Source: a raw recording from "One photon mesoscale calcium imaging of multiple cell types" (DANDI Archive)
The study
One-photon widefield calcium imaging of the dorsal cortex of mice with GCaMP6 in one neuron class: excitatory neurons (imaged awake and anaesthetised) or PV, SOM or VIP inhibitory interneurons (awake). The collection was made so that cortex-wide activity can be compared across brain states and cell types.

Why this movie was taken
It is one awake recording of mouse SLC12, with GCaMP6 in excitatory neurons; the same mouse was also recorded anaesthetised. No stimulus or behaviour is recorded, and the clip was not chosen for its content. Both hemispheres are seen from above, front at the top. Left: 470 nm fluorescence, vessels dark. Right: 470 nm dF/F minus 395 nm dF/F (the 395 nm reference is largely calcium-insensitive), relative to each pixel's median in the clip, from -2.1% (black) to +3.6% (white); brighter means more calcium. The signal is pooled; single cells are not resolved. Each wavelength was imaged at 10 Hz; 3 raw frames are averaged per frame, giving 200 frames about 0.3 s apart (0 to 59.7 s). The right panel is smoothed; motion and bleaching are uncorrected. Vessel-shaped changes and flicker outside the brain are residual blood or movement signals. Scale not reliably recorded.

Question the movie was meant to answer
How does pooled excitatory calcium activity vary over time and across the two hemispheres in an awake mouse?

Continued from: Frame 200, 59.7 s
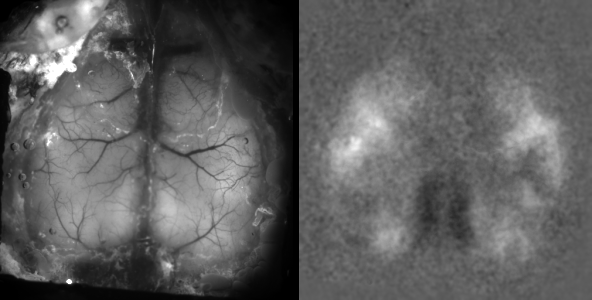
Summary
Excitatory neurons across dorsal cortex form a network linked by corticocortical, callosal and thalamic connections. GCaMP6 reports their pooled calcium, which follows firing over tenths of a second. Area names are inferred from position.

The network never settled. After a nearly cortex-wide lull (0.3–3.0 s) it moved through mostly paired patterns, many lasting only 0.3–0.6 s. Probable barrel and frontal motor areas were active together at 18.3 s, then nearly all areas sank by 19.8 s. Anterolateral–frontal arcs dominated from 23.7 to 24.9 s. Barrel areas rose from 27.9 s, ahead of frontal areas at 28.5 s, and a paired retrosplenial trough followed at 30.0 s. Lateral activity became right-biased at 36.3 s. Retrosplenial areas surged repeatedly from 38.7 to 43.2 s, often while anterolateral cortex was low, and limb areas took over at 44.1 s. Another cortex-wide low came at 48.6 s, a one-frame cortex-wide rise at 57.3 s, and paired lateral bands at 59.7 s. Shared thalamic or arousal drive, recurrent excitation and local inhibition probably shaped these changes.

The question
The movie answers this partly. Pooled excitatory activity changes territory quickly: similarity between successive patterns is about 0.4 after 0.3 s and near zero after 0.9 s. It is mostly bilateral: the mirror-symmetric part carries about 89% of the variance, and left–right correlation is about 0.95 in retrosplenial cortex but 0.7 in barrel cortex. In other mice, too, activity is most bilateral near the midline (PMC6510533), and barrel areas decorrelate during whisking (PMC8253780). One-sided moments are brief: left barrel cortex rises before the right at 18.0 s, right barrel cortex falls alone at 22.5 s, the right focus dominates at 36.3 s, and the left outlasts the right at 40.5 s. Cortex-wide lows (11.1, 19.8, 48.6 s) and broad rises (33.3, 57.3 s) interrupt the regional patterns. Causes remain open because behaviour was not recorded, blood and movement residue persists, and a slow upward drift lowers early and raises late values. One minute from one mouse cannot establish typical rates.

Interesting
1. Retrosplenial areas repeatedly dip as a pair (6.3, 10.8, 21.0, 30.0, 34.2, 54.3 s), with different sensorimotor patterns, while the midline darkens less. Similar paired dips occur in this mouse's anaesthetised recording, so waking behaviour is not required. In other awake mice, retrosplenial cortex shows the strongest deactivation around hippocampal ripples (PMC9876570), so hippocampal coupling is one candidate. I am confident of the dips, unsure of the cause. Test: record retrosplenial spikes, interneurons and hippocampal field potentials with face and body video.

2. Barrel areas flip between burst and trough within about 0.3–0.6 s (left at 28.5–29.1 s, both at 38.1–38.4 s). Recruited inhibition or synaptic depression could explain this; confidence is moderate, since movement or blood signal may exaggerate the lows. Test: image PV and SOM neurons with full haemodynamic correction, and silence each class.

3. Anterolateral and barrel territories sometimes take opposite signs across sharp, mirrored borders (29.4, 38.1, 40.2 s), though over the clip they correlate weakly and positively. In mice trained on a whisker task, whisker input briefly suppresses orofacial cortex (PMC8285666); such suppression, or separate orofacial and whisker drives, is plausible. Confidence is moderate for the pattern, low for the inputs. Test: map areas by stimulation, track whiskers and mouth, and silence callosal or thalamic inputs.

